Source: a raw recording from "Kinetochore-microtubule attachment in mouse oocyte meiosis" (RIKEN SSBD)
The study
The authors ask how the stability of kinetochore-microtubule attachments is regulated in space and time during meiosis I in mouse oocytes, and what part Aurora B and C kinases (B/C) play.

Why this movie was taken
It is one of a set of recordings of a sensor of Aurora B/C activity. One live mouse oocyte expresses a FRET sensor tagged with histone H2B, which places it on chromosomes. The archive says 500 nM AZD1152, an Aurora B/C inhibitor, was added 1.5 h after nuclear envelope breakdown, but the frame of addition is not recorded and this oocyte may be an untreated control. The stage at the first frame is also unrecorded. Left: confocal fluorescence, maximum projection of 5 planes 5 µm apart; green is the donor (shorter wavelength), magenta the acceptor (longer wavelength). They are scaled separately, so hue is not a calibrated ratio, and bleaching is uncorrected. Right: transmitted light, middle plane only. 47 frames, about 5.03 min apart, 0 to 231.3 min; field 30 µm, 0.119 µm per pixel. Smoothed, gamma 0.8, fixed contrast. Whole-field jumps are probably microscope re-centring.

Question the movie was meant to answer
Does the signal of the chromosome-bound Aurora B/C sensor change over time, and does it respond to AZD1152 if the drug was added?

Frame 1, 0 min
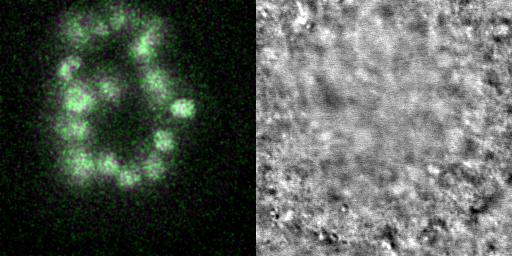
The oocyte's chromosomes are already condensed and separate, and the cell is probably in early prometaphase I. A mouse oocyte has 20 bivalents, each a pair of homologous chromosomes joined by crossovers and sister cohesion. In meiosis I, microtubules assemble into a spindle without centrioles, and the kinetochores of each homologue pair must attach to opposite poles. Aurora B/C phosphorylates kinetochore proteins and so destabilises their grip on microtubules, which allows wrong attachments to be corrected, while phosphatases oppose it.

The H2B-tagged sensor reports that kinase–phosphatase balance along chromatin. In the commonly used design, phosphorylation lowers FRET, so inhibition by AZD1152 should raise acceptor emission relative to donor.

Here roughly a dozen or more compact chromatin masses, some probably overlapping bivalents, form a ring about 15–20 µm across around a chromosome-poor centre. Transmitted light shows a smoother, granule-poor region there, with no clear nuclear rim or nucleolus, which fits breakdown of the nuclear envelope. The ring resembles the "prometaphase belt" known from other mouse oocytes, in which bivalents surround the forming spindle, but chromosomes still lying where the nuclear surface was could look similar. Microtubules are unlabelled. Both sensor channels are on chromatin, giving only a starting point for kinase activity.

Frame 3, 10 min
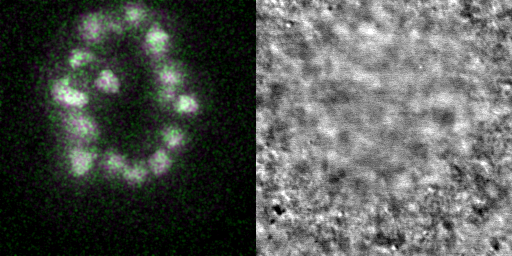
The chromosome-bound sensor shifts toward its acceptor signal over these 10 minutes. The acceptor-to-donor signal rises by roughly a quarter, already at 5 min and further by 10 min, on essentially every chromatin mass. In the usual H2B-linked design, phosphorylation lowers FRET (PMC4798973), so the sensor is probably losing phosphate because Aurora B/C is less active or opposing phosphatases are stronger. Donor falls while acceptor gains, which donor bleaching alone cannot do, and the cytoplasmic granules stay in register, so a depth change is unlikely. AZD1152 could do this to all chromosomes together, but the addition time is unknown, and a still-maturing acceptor could also raise the acceptor signal.

The bivalents meanwhile keep their order around the ring, with one mass still inside it. They look more discrete, from further compaction or simply better focus. The ring's flanks move apart by roughly 1–2 µm, and the central clearing widens slightly. Microtubules growing inside could be pushing bivalents outward, though a tilt of the ring would look similar. No bivalents have gathered onto a metaphase plate, so the cell still appears to be in prometaphase.

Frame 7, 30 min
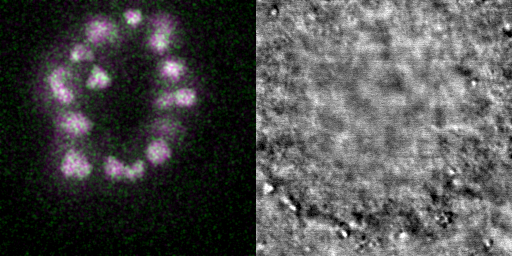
The chromosome-bound sensor continues its large shift toward acceptor on essentially every bivalent. The acceptor-to-donor signal climbs by another third in these 20 minutes, at least as much in total as in the first 10, although each step is now smaller. Donor keeps falling while acceptor still gains slightly. With the usual design, this means a continuing net loss of phosphate along chromatin, and the smooth, decelerating course fits slow entry of an inhibitor followed by dephosphorylation.

Bleaching common to the session is an unlikely cause: a neighbouring oocyte in the same set undergoes a similar large shift in these minutes, but two others hold an almost constant channel balance. Acceptor maturation would have to differ between oocytes to explain that. Inhibitor action is therefore the favoured reading, though no moment of addition is marked.

The bivalents hold the ring and most of their order, and the mass inside stays near the same flank. They shift by only about a micrometre, partly obscured by depth changes between frames. The ring's centre stays open and the granule-poor region persists, so the wider clearing was not a fleeting tilt. If a spindle is growing there, it has not yet drawn the bivalents onto a plate. Prometaphase continues, and whether attachments are stable cannot be seen here.

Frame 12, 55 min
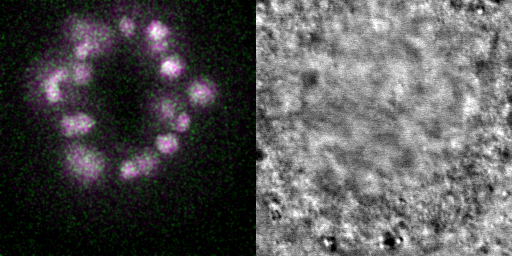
The bivalents are rearranging locally within the prometaphase belt rather than gathering onto a plate. The bivalent inside the ring moves about 2 µm outward and by 50–55 min lies along the belt's inner edge. On the opposite flank, one bivalent moves out by about 2 µm while two smaller masses change from a line along the belt to lying side by side, one of them now projecting inside it. The ring's very centre stays free of chromatin, and the ring becomes wider and rounder.

Because neighbours move in different directions, drift or tilt of the whole ring cannot explain everything, although depth changes blur some masses. Microtubules probably push on chromosome arms and pull intermittently on kinetochores. Active Aurora B/C would keep such early attachments easily reversible, but attachment itself is unseen here.

The sensor completes its shift: the acceptor-to-donor signal gains less than a tenth more, almost all by 45 min, and then levels off. The whole rise is close to an exponential with a time constant near 20 min, so dephosphorylation of chromatin has probably reached a new steady state. No second, synchronous step follows within this interval.

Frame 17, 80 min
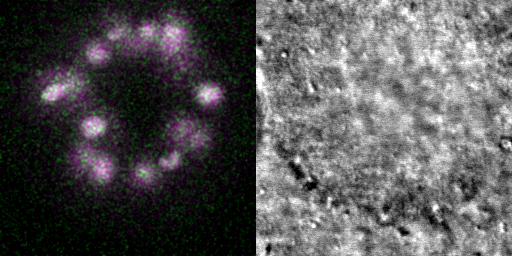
The bivalents keep the belt arrangement for another 25 minutes, with individual ones sliding about 1–1.5 µm in or out. On one flank an elongated bivalent moves outward by about 1.5 µm to 65 min and then returns, while its neighbour shifts toward the centre and changes from two-lobed to round, probably by turning. Such opposed moves suggest that microtubules act locally on each bivalent and attachments are still being adjusted, though neither is seen.

The bivalent projecting inside the opposite flank is still well inside the belt at 75 min. It has no distinct counterpart at 60 or 80 min. The cytoplasmic granules are also replaced at 60 min and are back in place at 65, then replaced again at 80, so the sampled depth jumped in those two frames and this bivalent probably lies just outside it. If we view the spindle end-on, bivalents aligning along its axis would be hidden by projection, so the absence of a visible plate is weak evidence about congression.

The sensor's channel balance now stays level, with no further response that could be tied to AZD1152.

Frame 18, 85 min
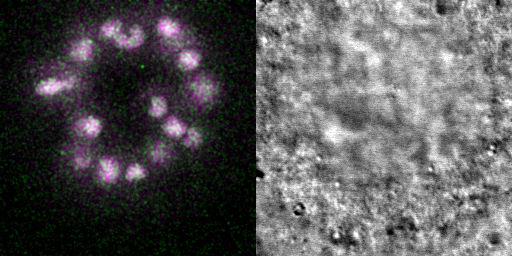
The bivalents still form the prometaphase belt, and the inner bivalent that had no counterpart at 80 min is distinct again, about 3–4 µm from the ring's centre. Many chromatin masses sharpen at the same moment, one beside the inner bivalent's flank blurs, and the cytoplasmic granules around the clear region are replaced by others. A changed sampling depth therefore explains most of the difference, and supports the earlier reading that this bivalent lay at another depth rather than joining the belt.

With better focus, about 14 or 15 masses resolve, including a curved one that may be a single bivalent bent at its crossovers or two overlapping. The belt has neither closed inward nor formed a visible plate. Microtubules probably hold these bivalents around a growing spindle, but that remains unseen.

The sensor shows no clear shift in channel balance, so there is still no sign of Aurora B/C activity falling abruptly.

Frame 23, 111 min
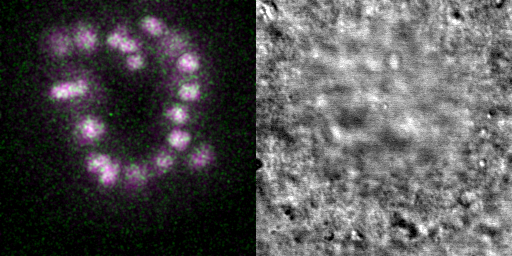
The bivalents are tightening into a narrower belt and clearing its interior. The inner bivalent, blurred for much of the interval but still traceable, moves about 2 µm outward, mostly after 96 min, and now sits in a nearly single-file row along that flank. Its previously outlying neighbour moves inward by about 1.5 µm, almost all in the last 5 minutes, while the elongated bivalent on the opposite flank also moves in. The roughly round ring thus becomes an oval, about 14 µm across its short axis instead of 17.

Opposed movements converging on one line fit a growing spindle that pushes bivalents off its interior and holds them near its surface, although a late tilt could contribute to the narrowing. Another round mass comes into focus from about 101 min just inside the belt, probably from another depth. No plate is visible.

The sensor's channel balance shows no sustained change, so this reorganisation gives no evidence of an abrupt Aurora B/C loss.

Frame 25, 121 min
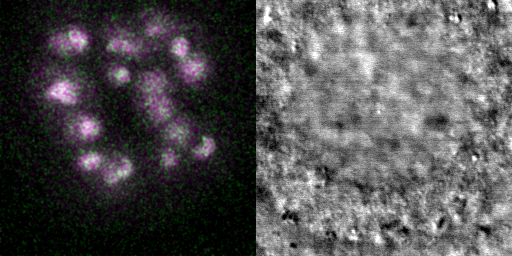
One flank of the prometaphase belt buckles inward, so bivalents again project over the interior that had just been cleared. Two neighbours in the single-file row shift toward the centre, by about 4 µm and 2 µm, mostly in the last 5 minutes, and line up obliquely across the ring. The bivalents above and below them barely move. The small round bivalent inside the belt at its upper end also moves inward by about 2 µm, mainly in the first 5 minutes.

The cytoplasmic granules outside the belt stay in register throughout, so the oocyte has not rolled or changed depth, and the buckle belongs to the chromosomes or their spindle. Microtubules may be carrying these bivalents over or into a reorganising spindle, perhaps as some begin to congress. The displaced pair also blurs, so part of the shift is probably in depth, and a spindle tilting within the cytoplasm would look similar. The cleared interior at 111 min was therefore not lasting.

No flat plate is evident. The sensor's channel balance stays within its usual variation, with dimming confined to blurred masses, so nothing points to a further Aurora B/C change.

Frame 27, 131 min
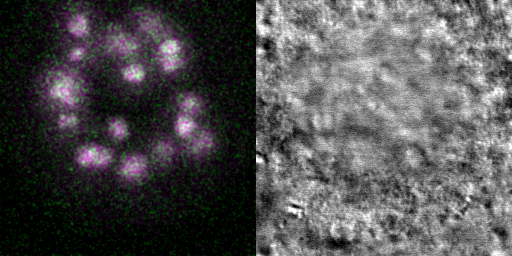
The bivalents undo much of the inward buckle within 10 minutes and rearrange individually around the belt. Of the displaced pair, the lower member moves back toward its original flank, about 1.5 µm by 126 min and probably farther by 131. The upper one instead approaches the round bivalent inside the belt; at 131 min only one mass is distinct there, so they overlap or one has left the imaged depth. The buckle I described at 121 min was therefore not the start of sustained congression.

Opposite, one mass resolves into two that lie about 3 µm apart at 126 min and 6 µm at 131, one toward the belt and one inside it. Another two-lobed mass opens into unequal parts. Overlapping bivalents sliding apart are likelier than homologues separating, because two neighbouring masses meanwhile come together.

Such uncoordinated motion fits reversible microtubule contacts, with depth changes contributing. No plate is apparent, and the sensor's channel balance shows no sustained shift.

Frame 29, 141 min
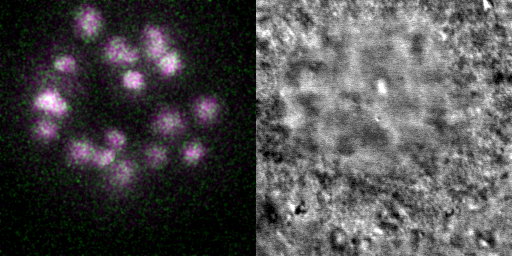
The bivalents spread back into a wider, rounder belt with an open centre, so the narrowing seen at 111 min was not lasting compaction. On one flank, two bivalents move outward by about 1.3 and 2.5 µm, mostly in the first 5 minutes, and the large mass between them follows mainly in the last 5, becoming more compact. On the opposite flank a crowded trio loosens: one member moves out by about 2 µm, mainly in the first 5 minutes, while its neighbour moves in by nearly as much and blurs. A two-lobed mass elsewhere opens into two about 2.7 µm apart, probably overlapping bivalents sliding apart.

A growing spindle could be pushing the belt outward, while the inward move suggests that each bivalent also feels local, reversible microtubule forces. Several masses sharpen as others blur, so depth or tilt contributes. No plate is evident, and the sensor's channel balance shows no sustained change.

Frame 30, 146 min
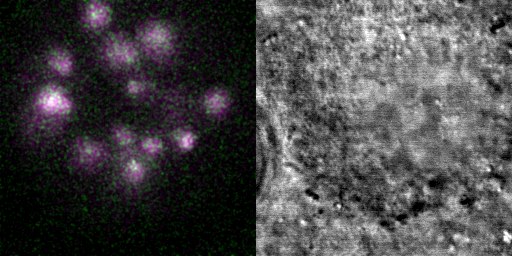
The sampled depth has probably jumped, as it did at 60 and 80 min, so most of this change is not chromosome behaviour. Chromatin masses blur or vanish over much of the belt, only about 11 remain distinct against roughly 15 before, and the granule pattern in transmitted light is replaced at the same moment. Curved parallel bands appear beside one flank. They may be the blurred rim of a large vacuole or injected droplet, like those in neighbouring oocytes of this set, or the oocyte surface. Transmitted light shows only one plane, so this does not establish that the chromosomes have approached the cortex.

The bivalents still surround an open centre. Most shift by only about 1–2 µm: one moves outward while a nearby one moves inward, which could be local microtubule forces or tilt. A large mass between them fades to haze, and a close pair becomes one blurred mass, better explained by depth than by loss or joining of bivalents.

No plate is visible. The sensor dims where chromatin blurs, without a clear change in channel balance that would suggest a change in Aurora B/C activity.

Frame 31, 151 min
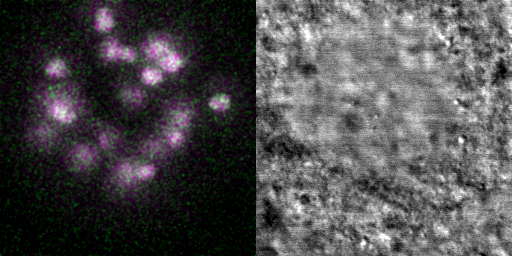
The bivalents still surround an open centre, and most of the change since 146 min comes from the imaging returning to its earlier depth. The granules seen at 141 min are back almost exactly where they were, so the oocyte did not roll: a brief shift of the focal plane explains 146 min. The broad granule-poor region is visible again, and the curved bands are gone, so they give no evidence that the chromosomes had approached the cortex.

About 15 chromatin masses are distinguishable. On one flank, a broad blurred mass resolves into two touching bivalents with a third just inside them, while a neighbour sharpens into two lobes. The mass that had faded to haze reappears inside the outlying bivalent, supporting displacement in depth rather than loss. Bivalents along the lower side blur instead, which suggests that the belt lies obliquely across the sampled planes. Most traceable ones shift by only about 1 µm, too little to separate microtubule forces from this change of depth.

No plate is visible. Sharper bivalents brighten in both sensor channels, with no consistent shift across the set, so Aurora B/C activity shows no abrupt change.

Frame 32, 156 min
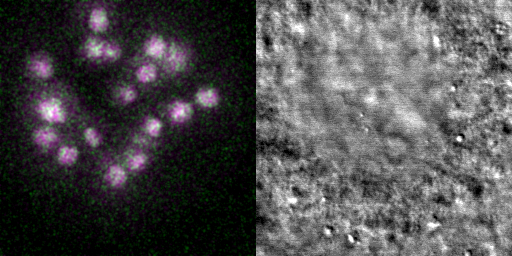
The bivalents remain spread around the belt while the whole oocyte drifts sideways by about 1 µm. Most masses share this displacement, and the cytoplasmic granules move with them, so the drift is not chromosome behaviour. The focus of individual bivalents also changes: those that were hazy along the lower half of the belt sharpen into compact, separate bodies, while one member of the touching pair across the belt blurs. The earlier haze was therefore defocus, not loss or decondensation. Because the granule pattern is largely retained, a small tilt of the chromosome set is likelier than a large change in depth of the oocyte. About 16 or 17 masses can now be distinguished, approaching the expected 20 bivalents and giving no sign of homologue separation.

Beyond the shared displacement, two adjacent bivalents on one flank separate from about 2 to nearly 4 µm, with one moving inward. Several there now form a loose, oblique row, perhaps through local microtubule forces or the changed tilt. Because the others remain across the open centre, this is not a metaphase plate.

The sensor brightens where bivalents sharpen and dims where they blur, without a common channel shift that would indicate a further change in Aurora B/C activity.

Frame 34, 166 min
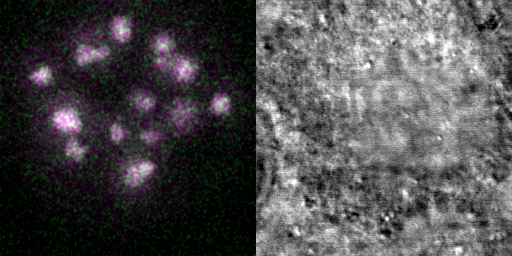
The bivalents do not build the loose oblique row into a plate. Instead, the row breaks up, mostly in the last 5 minutes, when the sampled depth jumps again. The outermost bivalent in the row moves away from its neighbour, which turns to haze, while the next one in dims and now projects inside the belt. At the row's other end, two bivalents close from about 3 to under 2 µm and become one elongated mass. A similar pair on the opposite flank first draws closer, then shows only one distinct body.

The granules persist to 161 min but are replaced at 166, and curved bands return where they appeared at 146 min, so a brief change of focal plane accounts for much of the last step. The pairs probably overlap in projection rather than join. Local microtubule forces may contribute. In mouse oocytes, stable bipolar attachment typically takes hours, so persistent disorder does not reveal whether Aurora B/C is inhibited.

The large mass opposite the row strengthens in acceptor signal, probably through overlap, but the bivalents share no sensor shift.

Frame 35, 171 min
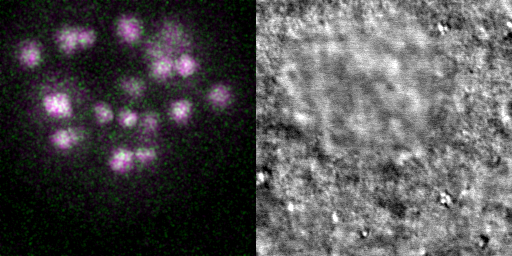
The imaging has returned to nearly its depth at 161 min, bringing the broad granule-poor region and most of the same granules back into view and removing the curved bands. The oocyte's bivalents remain separate around and within the open belt. A diffuse chromatin mass on one flank sharpens into a compact body, while its neighbour farther along the belt turns to haze. Such opposite focus changes fit a tilted chromosome set, not local condensation or decondensation.

One elongated mass resolves into two about 3 µm apart, supporting overlap of bivalents at 166 min; homologue separation is not indicated. Most bivalents on the opposite flank share a displacement of about 2–2.5 µm, whereas several on the first flank barely move. Tilt could stretch the belt this way, although outward pushing by spindle microtubules may contribute.

Three small masses now form a short row inside the belt, but one is dim and most bivalents lie elsewhere, so this is no metaphase plate. The sensor again varies with focus and shows no common channel shift, so there is no sign of abrupt Aurora B/C change.

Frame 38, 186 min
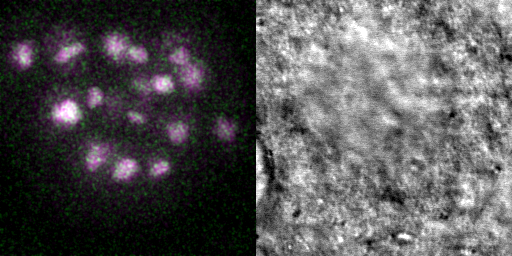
The bivalents keep rearranging around the open belt, and their short row inside it does not build into a plate. Two of the row's three members blur within 5 minutes; by 186 min only two small masses are distinct near there, one now close to the flank.

Along one edge, a bivalent closes on its neighbour from about 7 to 4 µm, mostly between 176 and 181 min, while the next pair spreads from 3 to 4 µm. The hazy chromatin on the opposite side resolves by 176 min into two bivalents. Two adjacent there draw together with a third by 181 min, before one moves inward alone.

Local, reversible microtubule forces could cause these unequal moves. The granule pattern is largely carried over from each frame to the next, merely sliding by 1–2 µm, so oocyte drift explains the motion that most bivalents share, including a late shift of about 1 µm, but not the changes in their spacing. Slow tilt could still contribute. A smooth, rimmed body comes into view at the field edge from 176 min, probably a vacuole or injected droplet.

About 16 masses remain, with no sign of homologue separation. One large bivalent brightens in both sensor channels, probably through focus or overlap; no common shift suggests abrupt Aurora B/C change.

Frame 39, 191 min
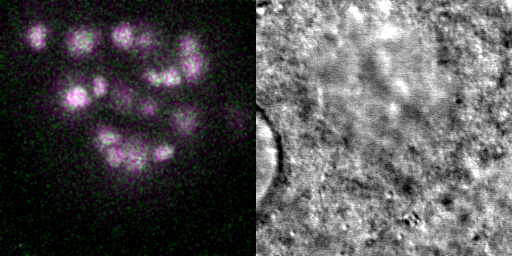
The bivalents keep their open-belt arrangement, and most of the change since 186 min is the whole oocyte drifting. Nearly all chromatin masses move together by about 1.5–2 µm, and the cytoplasmic granules and the granule-poor region move the same way, so the cell travels as a unit. A large, smooth, rimmed body enters more fully at the field edge, perhaps a vacuole or a droplet left by injection.

Beyond that shared motion, few bivalents move by more than about 1 µm, within what tilt could produce. Along the lower belt, one elongated blurred mass becomes two compact bodies about 2.3 µm apart. Overlapping bivalents coming into focus explains this better than homologues parting, since no other mass splits convincingly. The hazy partner beside an inner bivalent likewise sharpens, while an outlying bivalent and two others blur.

No plate forms. The sensor shows no channel shift shared across bivalents, so again there is no evidence of abrupt Aurora B/C change.

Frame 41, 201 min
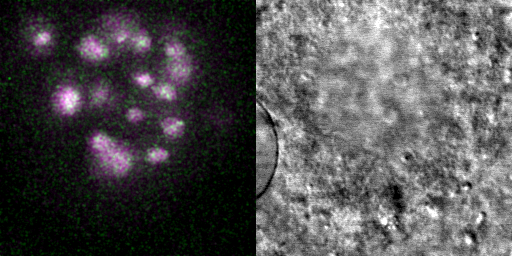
The bivalents rearrange within the open belt, and its upper part narrows from both sides. One flank and the mass just inside it move inward by about 1–1.5 µm, while a bivalent on the opposite upper edge moves about 1.5 µm the other way. Drift of the whole oocyte cannot produce converging motions. The granule pattern also carries over from frame to frame, so no abrupt change of depth lies behind them. A gradual tilt of the belt could still foreshorten it, and local microtubule forces may contribute.

Two adjacent bivalents inside the belt spread from about 2 to 3 µm, turning from level to oblique as the lower one moves steadily toward the belt's lower side. The three lower masses blur into one elongated body, best explained by overlap and defocus. The inner bivalent that sharpened at 191 min fades to haze, whereas one on the right flank becomes compact.

About 15 masses remain, scattered without a plate. The sensor follows focus, with no shared channel shift indicating abrupt Aurora B/C change.

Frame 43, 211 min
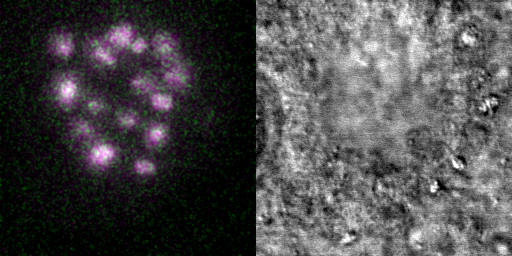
The bivalents now turn together around the open belt, as if the whole chromosome set, and perhaps the oocyte with it, has rotated by roughly 10°. Those along the lower side move about 2–3 µm toward the left flank, while the large bivalent on that flank moves up by about 1 µm. Two lower-right neighbours travel 2 µm, mostly in the last 5 minutes, yet stay nearly 4 µm apart. Such coherent motion argues against independent kinetochore pulling. The granules are replaced again, so rolling of the oocyte is likely, although spindle rotation could contribute.

One bivalent departs from this pattern: the outlier at the upper left moves in by about 2.4 µm, mainly by 206 min, and closes on both neighbours. Microtubules may be drawing it into the belt, or tilt is foreshortening the gap.

The elongated lower body resolves into a compact mass and a hazy one, supporting overlap. About 15 masses remain without a plate, and the sensor shows no shared channel shift.

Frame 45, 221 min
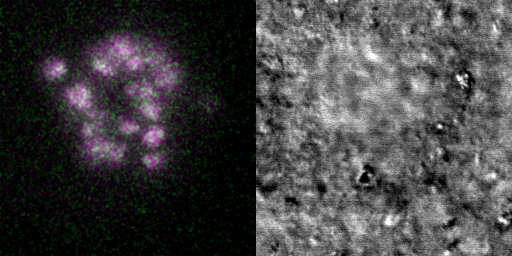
The bivalents stay around an open belt, but the coherent turn seen at 211 min does not continue. The left flank now moves inward and slightly down, and the lowest bivalent moves back to the right by nearly 1 µm. Together with another complete change of granules, this favours rolling of the oocyte over sustained spindle rotation.

In the last 5 minutes the upper bivalents move down by about 1.5–2 µm while the lower edge moves less, so the belt shortens from about 15 to 13 µm. The upper and right masses blur at the same time, so tilt explains this better than gathering onto a plate.

The outlying bivalent slides about 3 µm down outside the belt, nearing the left flank but leaving its upper neighbour, so it was not simply being drawn in, as I suggested at 211 min. The large lower mass broadens, then shows two parts about 2.4 µm apart, probably overlapping bivalents rather than parted homologues.

The brightest masses dim in both sensor channels, with no common shift indicating Aurora B/C loss.

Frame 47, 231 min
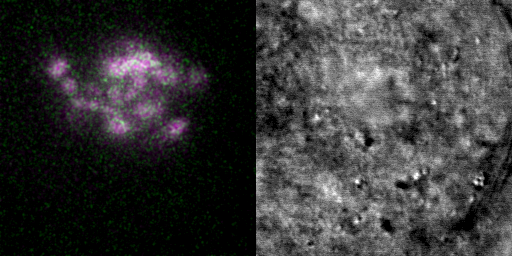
The bivalents now crowd into a flatter arrangement that hides the belt's open centre. The distance between its upper and lower masses falls from about 13 to 10 to 7.5 µm in two similar steps. The lower bivalents move up by 3–4 µm, while the left outlier hardly moves and a faint outlying mass on the right becomes clearer. Continued tilt, turning the belt more edge-on, explains this best: masses blur and overlap, total chromatin signal in the imaged planes falls, the granules are replaced, and curved bands, perhaps the oocyte surface or zona pellucida, appear on the right. In mouse oocytes the belt marks the rim of the future spindle equator (PMC12457643), so a belt seen edge-on would resemble a plate. Late congression could contribute, but an upper arc, separate lower masses and outliers at both ends do not make a convincing metaphase plate.

No homologue separation is evident when the recording ends. The upper arc looks somewhat more donor-rich than the lower right bivalent, but the spread between masses is no wider than before, so this is not a new sensor response. The sensor's only sustained common shift remains the early move toward acceptor, finished by about 45 min. Its size and course fit Aurora B/C inhibition beginning near the start of the recording, though AZD1152 addition is not recorded for this oocyte.

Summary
In meiosis I, a mouse oocyte must attach the homologues of 20 bivalents to opposite poles of a spindle built without centrioles. In other work, Aurora B/C phosphorylates kinetochore proteins and loosens faulty attachments, while phosphatases stabilise attachments. The H2B-tagged sensor samples this balance on chromatin.

At 0 min the condensed bivalents already form a ring around a chromosome-poor, granule-poor centre, resembling a prometaphase belt. The sensor shifts strongly toward acceptor from the first frames: about a third of the rise is complete by 10 min, four fifths by 30 min and nearly all by 45 min, after which the balance stays level to the end. From 50 to 141 min bivalents move individually in and out; the belt narrows at 111 min, buckles at 121 min and reopens by 141 min, while the surrounding granules change only gradually. Spindle microtubules probably drive some of this, but they are unlabelled. Brief jumps of the sampled depth alter single frames at 60, 80, 146 and 166 min and then reverse. From 151 min to about 201 min the oocyte drifts as its bivalents rearrange; from 211 min larger changes of depth or tilt set in. The belt stays open until about 221 min, then appears flattened by 231 min, most likely because it turns edge-on. No convincing metaphase plate or homologue separation is seen.

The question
The signal clearly changes. The displayed acceptor-to-donor ratio nearly doubles on all bivalents, with a time constant near 20 min, as donor falls by about a third and acceptor gains. In the H2B-linked Aurora B sensor studied in human cells, phosphorylation lowers FRET (PMC4798973), so the usual reading is loss of phosphate along chromatin. Donor bleaching cannot raise acceptor, and the granules show no depth change in the first 15 min. Of three other oocytes in the set, one makes a similar rise, while two stay almost flat, which argues against bleaching common to the session.

This oocyte was therefore probably inhibited, with AZD1152 acting from about the start of the recording. That remains an inference: addition is not recorded, treatment labels are missing, and acceptor maturation differing between oocytes is not excluded. No later synchronous step appears. Treatment records, calibrated ratios and a phosphorylation-dead sensor are needed.

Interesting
1. The oocytes fall into two groups, two with a large early shift and two nearly flat. In this movie the rise begins at once; in the other shifted oocyte it lags by roughly 10 min. Different drug access could do this. I am fairly confident of the grouping, less of its cause. Match each oocyte to its treatment, and time addition in the recording.

2. Bivalents repeatedly project inside the belt and move apart from neighbours (about 50–131 min), after the sensor has settled. They may make reversible microtubule contacts or pass over the spindle. Retained granules in the surrounding cytoplasm make rolling of the oocyte an unlikely cause of the 111–131 min buckle, so I am fairly confident of independent motion, but not of its driver. Track labelled kinetochores and microtubules in denser z-stacks, with and without low-dose nocodazole.

3. The open belt persists for over 3.5 h without a visible plate. The belt forms at the rim of the future spindle equator (PMC12457643), so an end-on view would keep it open in projection, and the final flattening makes viewing angle a serious explanation. Confidence in a true delay is low. Reconstruct the belt in three dimensions, timed from nuclear envelope breakdown, in control and inhibited oocytes.

